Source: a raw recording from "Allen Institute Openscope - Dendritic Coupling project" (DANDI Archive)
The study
The authors image layer 2/3 or layer 5 pyramidal neurons in mouse visual cortex, at two depths at once, to test whether coupling between apical dendrites and cell bodies depends on how well visual input matches predictions. Mice were habituated to Gabor sequences and natural movies, whose patterns were violated in later sessions.

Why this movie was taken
It is one excerpt of many recordings, not chosen for its content; here all movies play in their habitual forward direction. Awake, head-fixed female mouse 698808 (Rbp4-Cre;Camk2a-tTA;Ai93, 87 days), free to run on a wheel; anteromedial visual area. Two-photon GCaMP6f in layer 5 pyramidal neurons, brighter when calcium rises. Left: nominal depth 21 µm, aimed at apical dendrites. Right: 348 µm, aimed at cell bodies. Planes can bleed into each other, so a bright cell may ghost at the same spot. Contrast is fixed but separate, over a much narrower intensity range on the left. Motion-corrected, denoised; 9.5 Hz, 3 raw frames averaged, about 0.31 s per frame, 0 to 50.12 s. Scale not recorded. Movies: 'flower' 0.8-9.8 s; 'worms' 10.8-19.8 and 20.8-29.8 s; 'Touch of Evil' 30.8-39.8 and 40.8-49.8 s; 1 s blanks between. Running 0-12 cm/s, fastest about 25-30 s.

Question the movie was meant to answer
Which structures in each plane change brightness, when relative to the movies, blanks and running, and how do the two planes compare?

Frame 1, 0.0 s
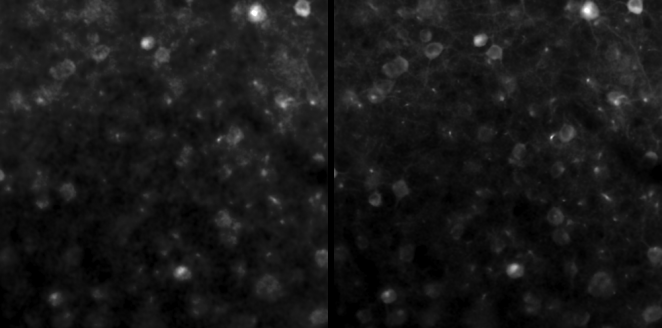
Layer 5 pyramidal neurons, the cortex's main output cells, are at rest or only weakly active here, in the gray interval just before the first movie. Each sends an apical dendrite up to a tuft in layer 1. From other work, inputs near the soma carry much of the sensory drive, while the tuft collects feedback and other long-range signals. Spikes can travel up the dendrite, and tuft calcium spikes can travel down and promote bursts. The experiment asks how tightly these two compartments are coupled as natural movies drive this higher visual area in a mouse free to run.

In the deep plane, most somata are dim rings because GCaMP6f fills the cytoplasm and is largely kept out of the nucleus. A few are bright and filled, which could mean raised calcium or simply heavy expression with indicator in the nucleus; one frame cannot tell. The small bright spots and short streaks among them are probably apical dendrites crossing the plane, with finer processes between.

The superficial plane repeats the same somata at the same positions. Layer 1 has almost no pyramidal cell bodies, so these are most likely bleed-through from below, displayed over a narrower range. Only signals without a deep counterpart can be credited to tufts with any confidence.

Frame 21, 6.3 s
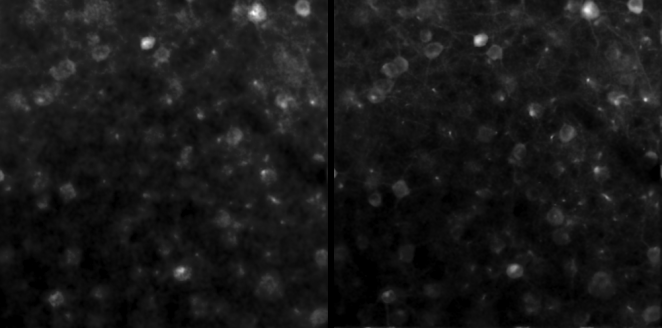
Layer 5 neurons fire in brief, staggered groups during 'flower', with no surge across the population after its onset. The filled soma at the top edge gives the strongest early event: it starts rising at 0.9 s and peaks at 1.3 s, its long dendrites lighting with it, probably as spikes of a burst invade them. A bright spot near the right edge flares at 0.9 s and a small profile between two lower-right somata at 1.6 s, all too near onset to be confidently visual. An upper-right soma peaks at 1.9 s, one of a touching pair at 3.2-3.5 s, and a left-edge soma at 1.9 and again at 3.5 s.

At 4.1 s the upper-left filled soma flares with dendrites while several others rise, including a right-edge soma with its ascending process. The filled soma dims over the next 1-2 s, as expected for GCaMP6f after a burst, but stays bright, so much of its resting signal is probably heavy expression. A mid-right soma peaks at 5.7 s around a spot visible at rest, so not every spot is a passing dendrite.

The staggering could reflect different preferred movie features, but one showing cannot exclude spontaneous firing or running. Superficial flares match deep ones in position and time, which supports bleed-through and gives no evidence of tuft coupling.

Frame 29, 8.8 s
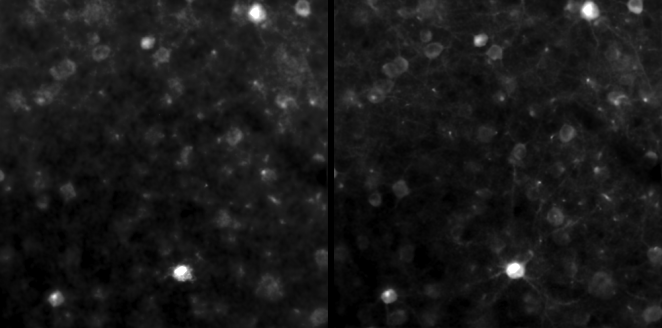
Three layer 5 neurons now fire within about 0.7 s of each other, another brief overlap, though most of the population stays quiet. Between 6.6 and 7.3 s the filled soma near the top edge, one at mid-right and one at lower left all brighten. The top-edge cell repeats its 1.3 s event and the mid-right cell its 5.7 s one, so neither marks a single moment of 'flower'. Thin dendrites light with the top and lower-left cells, probably as spikes invade them. The mid-right cell is near baseline by 8.5 s, while the other two fade more slowly, perhaps after longer bursts. Shared input from 'flower' could recruit all three, but so could a change in brain state or chance.

A fourth soma, at lower centre, starts rising by 8.5 s and flares at 8.8 s with dendrites radiating from it. A thin process above it brightens too, probably its own dendrite, although the link is not continuous. The fast rise suggests a burst, though saturation hides the peak.

All four somata flare at matching positions and times in the superficial plane, again as bleed-through predicts; no distinct tuft event is visible.

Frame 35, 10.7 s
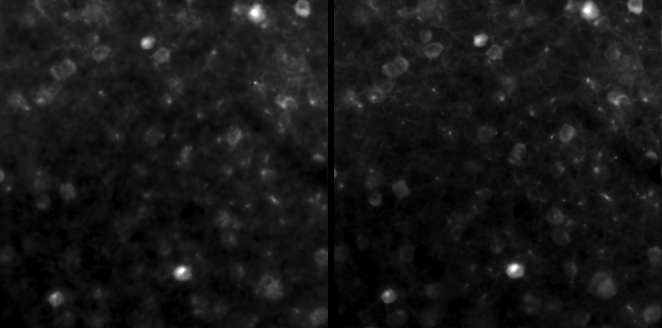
The neurons recruited late in 'flower' are now clearing calcium, and the gray interval from 9.8 s brings no population-wide offset response. The lower-centre cell's dendrites and the thin process above it fade almost completely by 9.5 s, while its soma remains bright at 10.7 s. Thin dendrites probably clear calcium faster because they have more membrane per volume, though they also start far dimmer. Their shared fading modestly supports the process belonging to this cell.

A lower-right neuron starts rising by 9.5 s, peaks at 9.8 s with dendrites extending from it, then fades. It began before the movie ended, so it is not an offset response. Its filled body overlaps a larger, dimmer round profile, probably a second soma. Beside the bright top soma, another cell brightens briefly around 9.8-10.1 s.

The lower-right flare appears superficially at the same place and time, broken into speckles, which fits imperfectly separated bleed-through better than tuft activity.

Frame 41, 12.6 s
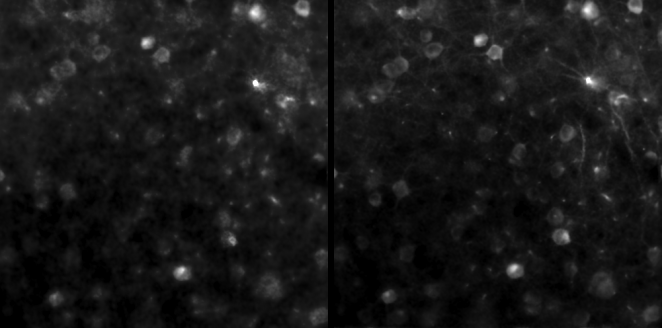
Layer 5 neurons stay mostly quiet for about 1.2 s after 'worms' begins at 10.8 s, so no population-wide onset response is visible. A dendrite-like spot near the right edge brightens only briefly, around 11.3-11.7 s. By 12.3 s, a dim soma at lower right and the ring-shaped soma beside the bright upper-left cell have risen; both remain raised at 12.6 s.

At 12.6 s a bright spot at upper right flares, with thin dendrites fanning out from it. It is probably an apical trunk where oblique branches leave, or the tip of a soma centred outside the plane. Two long processes below brighten in the same frame and may be its branches, lit by invading spikes, but neither can be traced to it without a break. A cell at the top left also brightens.

The clustering may reflect a shared movie feature; the 'worms' repeat can test this at about 22.3-22.6 s. Superficially, the spot and lower-right soma flare in place while the long processes are not evident, as expected from attenuated bleed-through.

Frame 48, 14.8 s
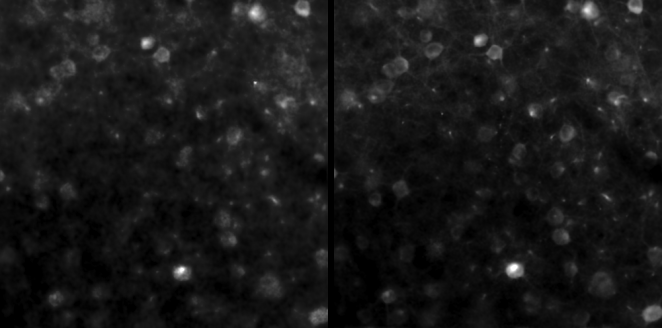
Activity in the layer 5 population passes to new cells. The upper-right spot and its fan of dendrites stay bright at 12.9 s, then fade to a small residual point by about 14 s. The two long processes fade over the same period. One runs past a neighbouring crescent-shaped soma, but that soma peaks only at 12.9 s, after the process is already bright, so the process more likely belongs to the spot's cell. A faster rise in thin dendrites could produce the same order.

The lower-right soma dims by 12.9 s and rises again at 14.2 s, suggesting two separate spike groups. A corner soma below it flares at 14.2-14.5 s, a cell left of the crescent soma brightens gradually from about 13.9 s, and the lower-centre cell flares again at 14.8 s. That cell also fired during 'flower', so it is not selective for one movie, if visually driven at all.

The superficial plane repeats these soma flares in place, still without a distinct tuft event.

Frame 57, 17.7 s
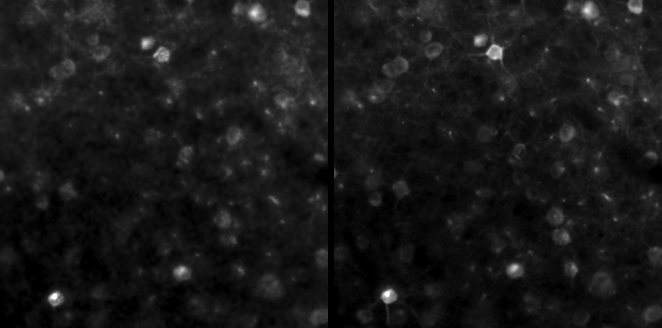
Activity in the layer 5 population keeps moving between cells, with some neurons firing again. The lower-centre soma fades gradually from its 14.8 s flare, and the cell left of the crescent soma is already dim at 15.1 s. The upper of two neighbouring somata at lower right rises slightly by 15.8 s, peaks sharply at 16.7 s and falls by 17.0 s. The lower-left neuron then brightens at 17.0 s, its descending process lighting with it. That is about 6.2 s into 'worms', close to the 6.1 s at which it began rising in 'flower', so it is not selective for one movie's content; a timing signal, running or chance could explain the match.

By 17.7 s the ring-shaped soma beside the bright upper-left cell flares with several dendrites, probably invaded by spikes. It was near baseline at 17.0 s, so this is a separate event from its 12.3 s rise. A small lower-right soma also brightens.

The 'worms' repeat can test this order at about 26.7-27.7 s, though faster running then will confound it. Superficially, the somata reappear speckled in place without clear dendrites, again favouring bleed-through.

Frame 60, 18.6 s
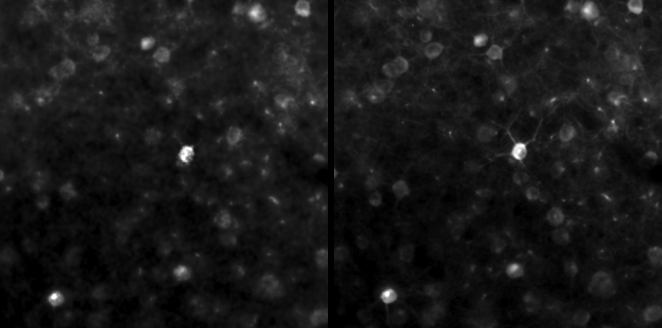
A central layer 5 neuron now fires strongly, probably in a burst, while the ring-shaped upper cell clears its calcium and is much dimmer by 18.3 s. The central soma is a dim ring at 17.7 s, rises slightly at 18.0 s and flares at 18.3 s with branching dendrites on several sides. At 18.6 s the soma is still at its brightest, but the dendrites are already slightly dimmer. Their faint rise at 18.0 s does not show that they led the soma, since thin processes gain and lose calcium faster than a large cell body.

A soma between these two cells brightens briefly at 18.0 s, and two small ring-shaped somata below the central cell rise modestly from 18.3 s. A streak up and to its right also brightens by 18.6 s, but cannot be traced to it. The 'worms' repeat can test the central flare at about 28.3 s, again during faster running.

Superficially, the central soma appears speckled in place with at most a faint stub of dendrite, consistent with bleed-through.

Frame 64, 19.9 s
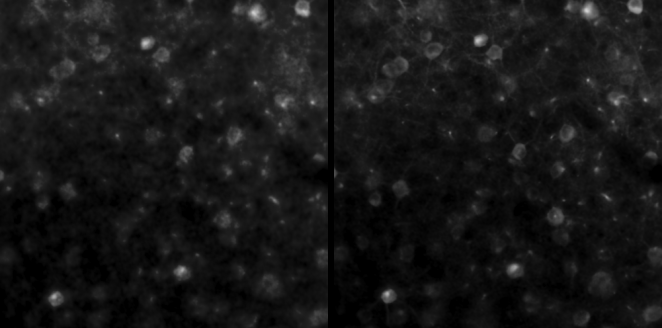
The central layer 5 neuron is clearing the calcium from its burst, and no comparably strong soma flare replaces it before 'worms' ends at 19.8 s. Its soma dims from 18.9 s and is a faint ring again by 19.9 s. Its side dendrites are almost gone by 19.2 s, though a thin stub remains above the soma, in keeping with faster clearance from thin processes. The two small ring-shaped somata below also fade by about 19.2-19.5 s, so their modest rise was brief.

Weak activity appears elsewhere: two somata to the right and lower right of the central cell brighten slightly by 19.5-19.9 s, and fine processes at the top left show up at 19.9 s. With one frame so close to movie offset, these cannot be called an offset response.

Superficially, the central ghost fades in step with the deep soma, frame by frame from 18.6 to 19.9 s. That shared decay is what bleed-through predicts and leaves no sign of separate tuft activity.

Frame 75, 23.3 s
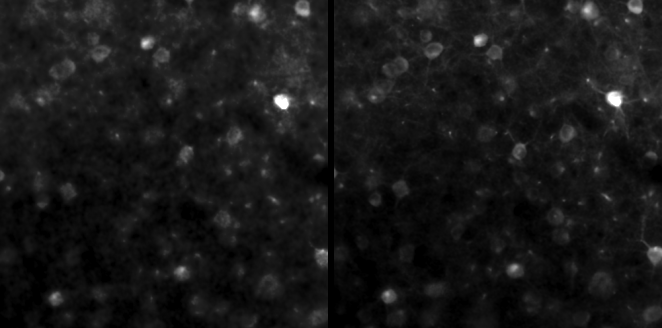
Layer 5 neurons again show no population-wide surge as 'worms' restarts at 20.8 s; activity stays confined to a few cells and small processes. A spot left of centre, probably a dendrite in cross-section, brightens around 21.1-21.4 s. An upper-left soma peaks at 21.7 s, and spots near the upper-right bright somata and beside the lower-centre cell flare briefly at 22.1 s. The central cell that burst at 18.3 s rises modestly with a thin dendrite at 22.4-22.7 s, then partly dims, and the lower-left soma has a small rise at 22.7 s.

An upper-right soma, still dim at 22.7 s, flares strongly from 23.0 s with dendrites on several sides, probably during a burst. The right-edge soma below it rises slightly at 21.4 s, falls back, then brightens with its ascending process by 23.3 s.

The 12.6 s spot-and-fan event has no comparable counterpart at 22.7 s, arguing against reliable movie locking. The flaring soma touches the crescent-shaped cell that peaked at 12.9 s but is a different neuron: the crescent itself hardly changes, so its event does not repeat either. Superficially, both flaring somata match in place and time, again favouring bleed-through.

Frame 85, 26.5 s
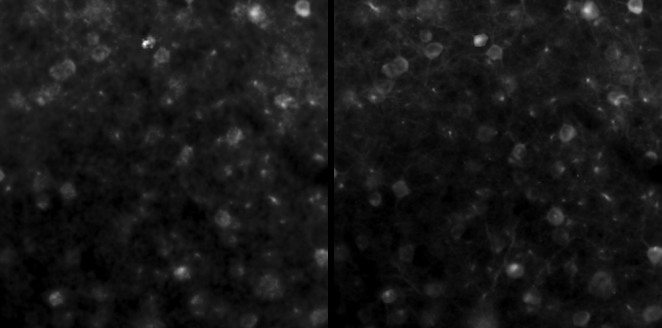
Layer 5 activity stays confined to individual cells as the mouse enters its fastest running; no general surge is visible by 26.5 s, although fewer than two seconds have been sampled.

The upper-right neuron clears much of its calcium by 24.0 s and its dendrites fade, leaving its own rounded body and the neighbouring crescent as separate outlines. This confirms that the crescent-shaped cell, active at 12.9 s, did not fire at the matching time of the second 'worms'. The right-edge soma peaks at 23.6 s, as the central cell rises again. Lower down, the upper of two adjacent somata flares at 24.9 s, then fades by 26.5 s. This is the position that peaked at 16.7 s, so it fired almost two seconds too early for movie locking.

At 26.5 s thin processes light around the lower-centre soma without a matching somatic flare, while a diffuse glow appears at the bottom edge. They may belong to an out-of-focus neuron there, so assigning the earlier process to the lower-centre cell is less secure.

Superficially, the ring-shaped soma flares in place, while the bright upper-left ghost fragments despite an intact deep soma, probably from imperfect crosstalk removal.

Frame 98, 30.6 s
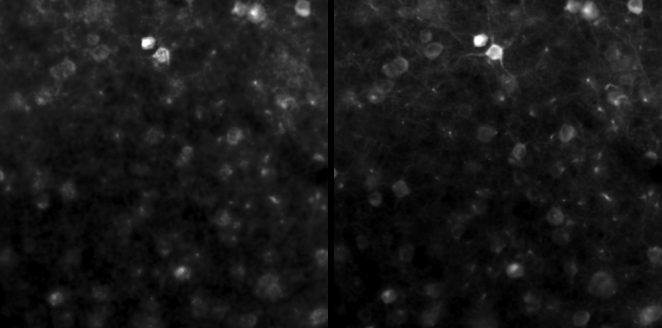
Layer 5 firing stays confined to a few neurons through the fastest running, so this bout brings no general surge. Dendrites converge on the bottom-edge glow at 26.8 s, supporting an out-of-focus neuron there. The lower-left neuron flares at 27.1 s with its descending process, about 6.3 s into the movie. It fired at nearly the same delay in the first 'worms' and in 'flower', so its timing recurs across two different movies rather than marking a 'worms' feature. Its smaller rise at 22.7 s shows that it also fires at other delays.

The rest of the order is not repeated. By 27.7 s the bright upper-left filled soma, rather than its ring-shaped neighbour, flares with far-reaching dendrites, probably during a burst. Its dendrites largely fade by 28.7 s while the soma stays bright to 30.6 s. The central cell shows no flare near 28.4 s. Instead, a top-edge soma fires with a long, thin process.

Blank-period activity is sparse: a hooked process above the crescent-shaped soma lights at 30.3 s, and the ring-shaped neighbour flares with dendrites at 30.6 s. With no matching flares in the earlier blanks, a reliable offset response is unlikely.

Superficially, these somata flare in place without the long dendrites, again favouring bleed-through.

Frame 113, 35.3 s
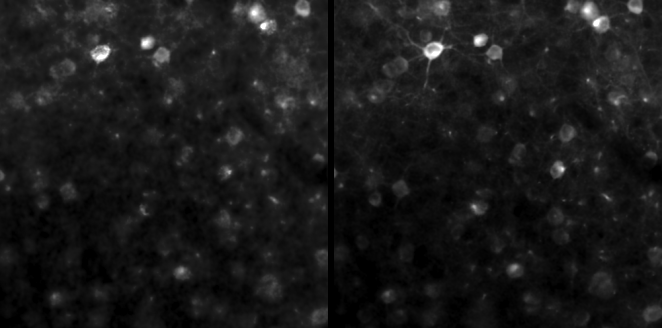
Layer 5 neurons again respond as individuals rather than surging together when 'Touch of Evil' begins at 30.8 s, but several become active together by 35.3 s. A right-of-centre soma is bright at 31.5 s, fades by 32.8 s and brightens again at 35.3 s, probably two spike groups. The ring-shaped neighbour clears its 30.6 s calcium, then flares again with dendrites at 33.4 s and stays bright to about 34 s; having fired during 'worms' and a blank, it is not specific to this movie. The filled top-edge soma that fired twice in 'flower' flares in the same frame, its long dendrites lighting briefly.

By 35.3 s an upper-left soma, still a dim ring at 34.7 s, flares with dendrites on several sides, probably invaded by burst spikes. The cell beside the filled top-edge soma, a central soma and one at the top edge also brighten. Shared visual input, brain state or chance could align them; the repeat can test this near 45.3 s.

Superficially, these somata recur in place, some only as fragments, without the long descending dendrite, consistent with bleed-through.

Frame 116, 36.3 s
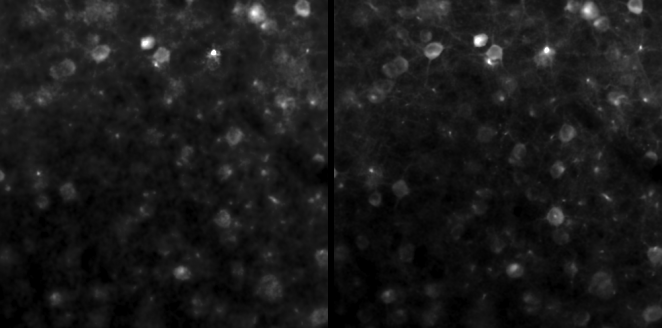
The cells that brightened together near 35.3 s now clear calcium, while activity passes to a few others. The upper-left soma holds its flare at 35.6 s, then falls sharply by 35.9 s. Its side dendrites fade almost completely, leaving the descending process faint, as expected after a brief burst. The central soma, the right-of-centre soma and the cell beside the filled upper-right soma also dim, so their overlap was short.

A ring-shaped soma lower right of centre rises by 35.9 s and is brighter at 36.3 s. A small spot right of the upper ring-shaped soma brightens at 35.9 s and flares at 36.3 s, with short processes and a diffuse glow beside it. This is probably an apical trunk emerging from a soma just out of focus. The spot's earlier rise could reflect faster dendritic calcium, not dendritic initiation. A crescent below the ring-shaped soma also flares, perhaps a separate cell.

Superficially, the spot and crescent match in place and time, so tuft activity cannot be inferred. The repeat can test these events near 46 s.

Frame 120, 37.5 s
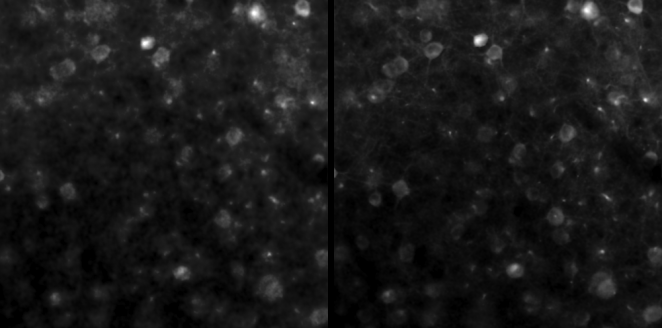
Layer 5 activity now shifts from cell bodies toward small dendrite-like structures, as the previous group clears calcium. The flared spot and its diffuse glow collapse together by 36.9 s, leaving a faint point, which supports one apical trunk and an out-of-focus soma. The ring-shaped soma lower right of centre dims sharply by 36.6 s, suggesting only a few spikes, and the crescent below the upper ring-shaped soma fades by 36.9 s.

Beside the right-hand crescent-shaped soma, the hooked process that lit at 30.3 s in the blank lights again at 36.6-36.9 s and then fades, while that soma barely changes both times. It is therefore probably a passing dendrite of another cell, though a local dendritic event is possible. A short-tailed spot nearby flares at 36.9-37.2 s, and a right-edge spot brightens by 37.2 s. The filled body in the overlapping lower-right pair, active at 9.8 s during 'flower', brightens again from 36.9 s.

Superficially, the two spots match in place and time while the hook is not evident, again favouring bleed-through.

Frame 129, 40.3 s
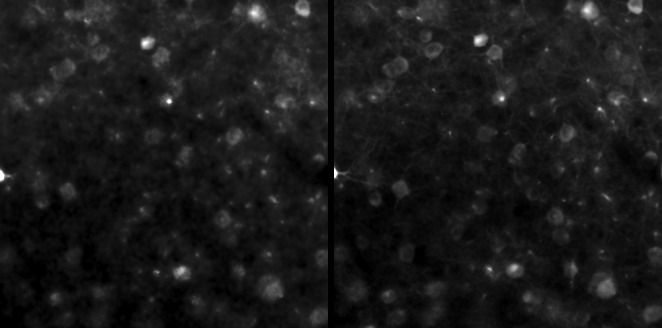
A layer 5 neuron cut off by the left edge fires the strongest burst of this interval just before 'Touch of Evil' ends at 39.8 s. Its dendrites begin to show at 39.4 s and extend far through the tissue at 39.7 s, probably invaded by spikes. By 40.3 s the long branches have largely faded, while the soma and a short stub stay bright. Its rise precedes movie offset, so it is not an offset response; the repeat can test it near 49.4-49.7 s.

Before this, activity is brief and scattered. A lower-right spot and the lower-centre soma peak together at 38.1 s, a curved process right of centre lights at 38.1-38.5 s, and a soma up and to the left of the lower-centre cell peaks around 39.1-39.4 s.

At 40.3 s, in the blank, activity becomes broader than at any earlier moment: spots at the top left, on an upper-central soma and beside the lower-centre cell brighten, with somata to its right and below and several dim bodies near the bottom. No comparable rise followed the three earlier movies, so a general offset response is unlikely. The animal is slowing then, and a change in brain state is another candidate.

Superficially, the edge soma and upper-central spot match in place and time, without the long dendrites, again favouring bleed-through.

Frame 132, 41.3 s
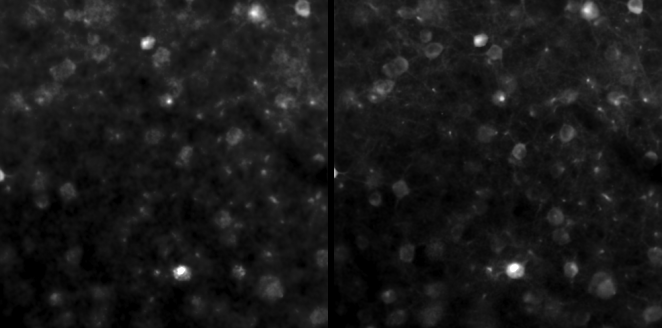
The layer 5 population shows its broadest overlap so far across the blank and the restart of 'Touch of Evil' at 40.8 s, although most cells still stay quiet. The left-edge neuron clears its burst calcium, its soma shrinking toward a dim point by 41.3 s. The spot on the upper-central soma flares at 40.7 s and fades through 41.3 s. A top-left spot and a soma below and right of the lower-centre cell peak with it, as do several dim bodies near the bottom.

The central ring-shaped soma is already rising at 40.7 s and peaks at 41.0 s with two thin dendrites, probably after a few spikes. By 41.3 s the lower-centre soma flares with short dendrites and its right-hand neighbour brightens. Because the overlap begins before the movie, onset cannot have started it, though it may have recruited the later cells. The lower-centre cell has fired at other movie times, and no matching flare occurred near 31.3 s. Slowing of the run, arousal or recurrent activity could produce such an overlap; nothing here reports which.

Superficially, the upper-central spot and both lower somata match in place and time, again favouring bleed-through.

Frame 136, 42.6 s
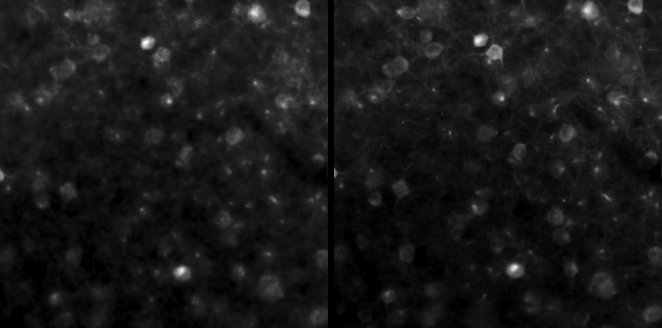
Layer 5 activity narrows again to a few cells about two seconds into the second 'Touch of Evil'. The lower-centre neuron's short dendrites fade markedly by 41.6-41.9 s, while its soma dims gradually but stays bright at 42.6 s, again consistent with faster clearance from thin processes. Its right-hand neighbour keeps rising to 41.9 s, then falls much of the way to baseline by 42.6 s. The spot on the upper-central soma flares a second time at 41.9-42.2 s.

Other cells take over. A partly filled soma right of centre brightens weakly at 41.9-42.2 s, and a small soma above and left of the lower-centre cell rises from 42.2 s, brightest at one side, perhaps where a dendrite leaves it. At 42.6 s the upper ring-shaped soma flares with a short descending process. Its 33.4 s flare predicted about 43.4 s, so this event comes nearly a second early, arguing against precise movie locking. The curved process right of centre, lit at 38.1-38.5 s, brightens again without any adjacent soma flaring, probably as a dendrite of a cell elsewhere.

Superficially, the lower-centre ghost fades in step, but the upper ring-shaped cell brightens only weakly and the curved process is not evident, so no separate tuft event appears.

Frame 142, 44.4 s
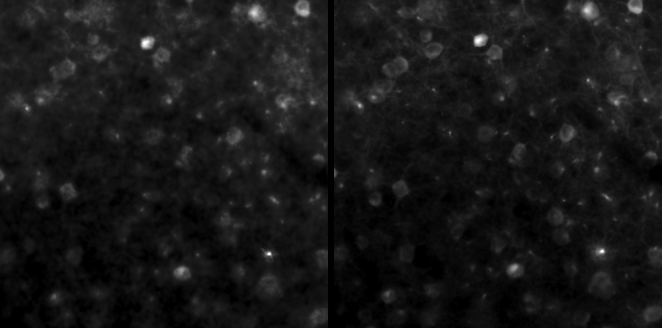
Layer 5 activity keeps moving between individual cells, and the repeat of 'Touch of Evil' does not reproduce the 33.4 s events. The upper ring-shaped soma loses most of its calcium by 43.2 s and does not flare again at 43.4 s; the filled top-edge soma shows no clear rise then either. A top-left soma peaks at 42.9 s and fades by 43.8 s, probably after only a few spikes; it also brightened during 'worms' at 12.6 s. The bright upper-left filled soma jumps at 43.2 s without the far-reaching dendrites of its 27.7 s flare. Its signal now begins to fall within a second, whereas in that earlier event it stayed saturated for about two, so fewer spikes probably explain the difference.

The curved process fades by 43.2 s while the nearby crescent-shaped soma stays steady, again suggesting another cell's dendrite. At 44.1-44.4 s a lower-right spot flares with a small halo, probably an apical trunk or the tip of an out-of-focus soma. It also flared at 38.1 s, but about 3.7 s later in the movie. A left-side spot brightens too.

Superficially, the filled soma and both spots match in place and time, so bleed-through remains the simplest reading.

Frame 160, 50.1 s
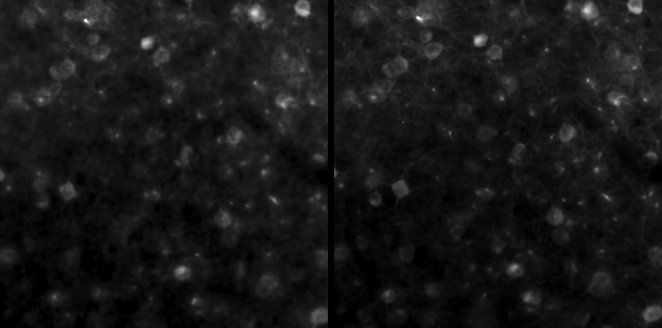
Layer 5 neurons keep firing in small numbers through the rest of 'Touch of Evil', and the events predicted from its first showing largely fail to return. Near 45.4 s the upper-left group does not flare together, nor does the spot beside the upper ring-shaped soma at 46.3 s. The left-edge burst has no counterpart near 49.7 s.

Instead, the hooked process lights again at 45.7 s, off its earlier movie time and with the crescent-shaped soma steady. A diamond-shaped soma on the left flares with dendrites at 46.3 s, falls, then rises again at 47.9 s, probably two spike groups. A top-left soma flares with dendrites at 46.7 s, a lower left-edge soma peaks at 47.9 s and the crescent-shaped soma peaks at 48.5 s. The ring-shaped soma lower right of centre bursts at 49.2 s, its dendrites gone by 50.1 s, and the corner soma flares at 49.5 s.

The top-left spot and the soma below and right of the lower-centre cell, active together at 40.7 s, peak together again at 49.8 s. The soma starts before movie offset, and earlier blanks show no match, so this pairing is not a simple offset response.

Superficially, the somata recur speckled without dendrites and the spot matches, so this recording gives no clear evidence of independent tuft activity.

